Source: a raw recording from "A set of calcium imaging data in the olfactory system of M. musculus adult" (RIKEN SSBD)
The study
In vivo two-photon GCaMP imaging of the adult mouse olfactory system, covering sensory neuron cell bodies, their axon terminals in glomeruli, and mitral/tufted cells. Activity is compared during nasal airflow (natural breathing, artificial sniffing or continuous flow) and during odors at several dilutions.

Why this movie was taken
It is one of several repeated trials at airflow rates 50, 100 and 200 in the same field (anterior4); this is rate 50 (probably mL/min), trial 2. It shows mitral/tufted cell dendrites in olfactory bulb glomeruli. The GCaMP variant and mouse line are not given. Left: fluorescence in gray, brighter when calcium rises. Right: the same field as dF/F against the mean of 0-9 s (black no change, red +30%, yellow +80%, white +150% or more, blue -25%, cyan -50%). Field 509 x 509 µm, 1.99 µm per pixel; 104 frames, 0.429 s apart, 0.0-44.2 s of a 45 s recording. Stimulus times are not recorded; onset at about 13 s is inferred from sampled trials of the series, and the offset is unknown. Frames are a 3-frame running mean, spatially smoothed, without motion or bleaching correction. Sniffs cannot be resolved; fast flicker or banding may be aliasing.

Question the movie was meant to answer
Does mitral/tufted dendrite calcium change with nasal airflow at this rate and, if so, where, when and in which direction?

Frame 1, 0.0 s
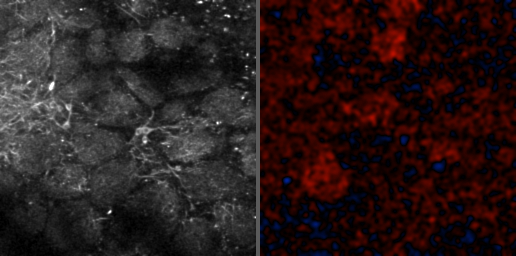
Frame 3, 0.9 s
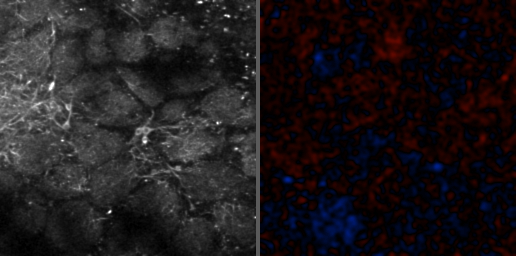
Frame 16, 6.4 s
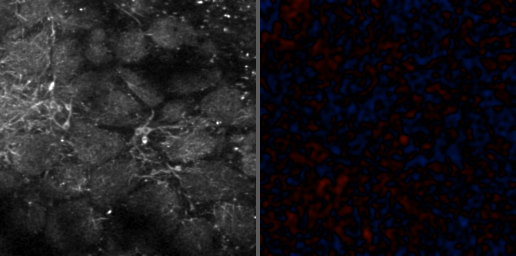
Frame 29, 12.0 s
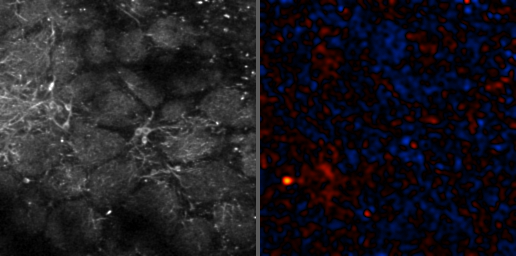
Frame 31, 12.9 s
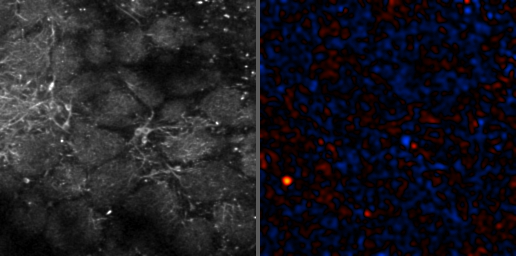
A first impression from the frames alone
The glomerulus that airflow suppresses is also among the most restless in baseline, moving both ways before onset. Seen: the same territory is raised at 0.0 s, dips about 10% at 5.6-6.0 s, rises about 10% at 11.2-12.0 s, then stays about 12-17% low from roughly 16 to 26 s while its neighbours are excited. The notes treat these as separate events. Inference: suppression may show where tufts carry visible tonic or bursting drive that can be removed. A quieter glomerulus receiving the same inhibition would show little change. Spontaneous variability might therefore predict the sign of the airflow response. Part of the 0.0 s rise may be a scan-start effect.

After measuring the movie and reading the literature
Restless smell-bulb glomeruli dim more in airflow
In one patch of mouse olfactory bulb, glomeruli whose calcium signal wandered most before air was blown through the nose tended to dim more during the air stream, but part of this may arise because the steadiest ones were also the ones air excited most, and wandering did not tell which would first be excited.

Mitral/tufted tufts have ongoing calcium activity before air is pushed through the nose. Is a glomerulus that loses calcium in airflow one that was restless beforehand? The control that matters most, holding early excitation constant, is only borderline (rho -0.44, p 0.053; significant in 3 of 6 movies, not the main one). The claim is therefore narrow.

The observation is real. In the small lower-left glomerulus calcium dips 14% at 5.6 s, rises 9-12% at 11-12 s, and sits 21-25% low from about 16 to 22 s. The rise at 0.0 s is shared by the whole field and should be discounted. The first reader missed a brief rise of about 25% at 13.3-15 s, perhaps spill from strongly excited neighbours. Interleaved halves agree, so this is not photon noise. Suppression repeats in all five other movies, weakly at rates 100 and 200. Restlessness ranks 1, 1, 4, 4 of 21 at rate 50, then 6 and 7.

I ran the test the first reader proposed. Over 21 territories, baseline variability correlates with later loss of fluorescence (about -0.65): negative in 6 of 6 movies, nominally significant in 5, or 4 using total SD. Five of the seven most restless are among the seven most suppressed. It survives removal of this glomerulus, absolute units and use of post-flow variability; pseudo-onsets give nothing. Tiles agree, even after control for excitation (-0.34, beyond all 511 toroidal shifts). Smoothing does not create it: frames sharing no raw data give -0.50.

Against it: the steadiest glomeruli are those air excites most. In later windows the controlled relation falls to -0.37 to -0.40, p 0.08-0.11, and to -0.33 uncontrolled without extreme territories (p 0.23). Sign is not predicted: 20 of 21 territories end below baseline, and three of the seven most restless are first excited by 69-164%. Steadying during flow occurs in 17 of 21. The within-glomerulus level effect is inflated by regression to the mean. All movies share one field. Inhibition versus loss of excitation is untested.

The principle is in print: PMC6597857 shows suppression visible only when ongoing activity is high, and suppression by clean air. PMC13116878 describes a basal activity map permitting decreases; PMC3578271 finds that background rate does not set sign. New is only the graded relation under steady odorless flow. The probable source, Iwata et al. 2017 (inferred), could not be opened. Verdict: real observation, partly supported interpretation, new case of a known kind.

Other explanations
1. Low SD marks strongly airflow-driven glomeruli, whose late signal is raised by residual excitation; SD relates to suppression through drive. About 35%, and probably contributes. For: SD-peak rho -0.61; C200, A108, B140 have the lowest SDs and strongest excitation; the partial relation loses significance in late windows. Against: partial still negative in 6 of 6 movies; tile partial -0.34 beyond the toroidal null; 9 weakly excited territories give -0.53, but p 0.14. Pseudo-onsets do not test this rival.
2. Regression to the mean from raised baselines: about 5% as main cause across glomeruli (pseudo-onset rho near zero), but substantial for the within-glomerulus effect. P215 in 50_4 fell before onset.
3. Motion, focus, bleaching, display: about 3%. Shifts 0.2-0.4 px, local suppression with recovery.
4. Photon noise, dimness or averaging: under 2%. Split-half coherence, F0 partial, absolute units; differences between frames sharing no raw frames give -0.50, p 0.021, though partial only -0.32, p 0.16.
5. Indicator gain or background: under 5%. Would scale excitation up with SD; the observed relation is inverse; rho -0.67 to -0.71 for assumed offsets -0.02 to 0.04.
6. Withdrawal of excitatory input instead of inhibition: a mechanism within the main reading, untestable here; PMC8059884 favours reduced glutamate for odor suppression.

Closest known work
PMC6597857 (opened): nearest. GCaMP6f mitral and superficial tufted cells under artificial inhalation; fluorescence decrease 'only apparent when ongoing activity (reflected in preodor fluorescence) is sufficiently high'; clean air alone can suppress (21 of 231 sTCs). Same: baseline-dependent visibility of suppression, including by air. Differs: single cells and inhalation-triggered dips, an example rather than a correlation over glomeruli, not sustained flow. What is left as new: a graded relation over 21 territories in one field under continuous odorless flow, not yet separated from excitation strength.
PMC13116878 (passages opened): stable glomerulus-specific basal activity map in awake mice; fluctuations in high-ratio glomeruli; basal activity permits graded decreases. No test of fluctuation against airflow suppression in the passages read.
PMC3578271 (passages opened): juxtaglomerular cells; background rates of excited and inhibited cells overlap, so sign has other determinants, as here. Differs in cell type and odor stimulus.
PMC8059884 (passages opened): MT calcium suppression nearly always accompanied by glutamate suppression, for odors; the proposed dual imaging partly exists.
PMC11908152 (passages opened): odor-driven MTC glomerular suppression and interglomerular inhibition model; no variance predictor seen.
PMC4219419 (opened, a check, no matches). PMC3610170, PMC7378796: abstracts only.

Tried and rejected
Photon noise (split halves). Motion or duplicated frames. Whole-field fluctuation (seed maps). Dependence on T or P215 alone. Brightness and offset. Arbitrary time (pseudo-onset). Hand-picked ROIs (tiles). Running-mean smoothing (frames sharing no raw frames). Rejected as too strong: variability predicts response sign; the within-glomerulus level effect is free of regression to the mean; flow-time steadying is special to suppressed glomeruli (17 of 21 steadier, although it is deeper where suppression is deeper, rho 0.55, p 0.01). Not excluded: confounding by excitation. P values assume independent territories and are nominal. Only one field; 100_3 and 100_4 not opened.

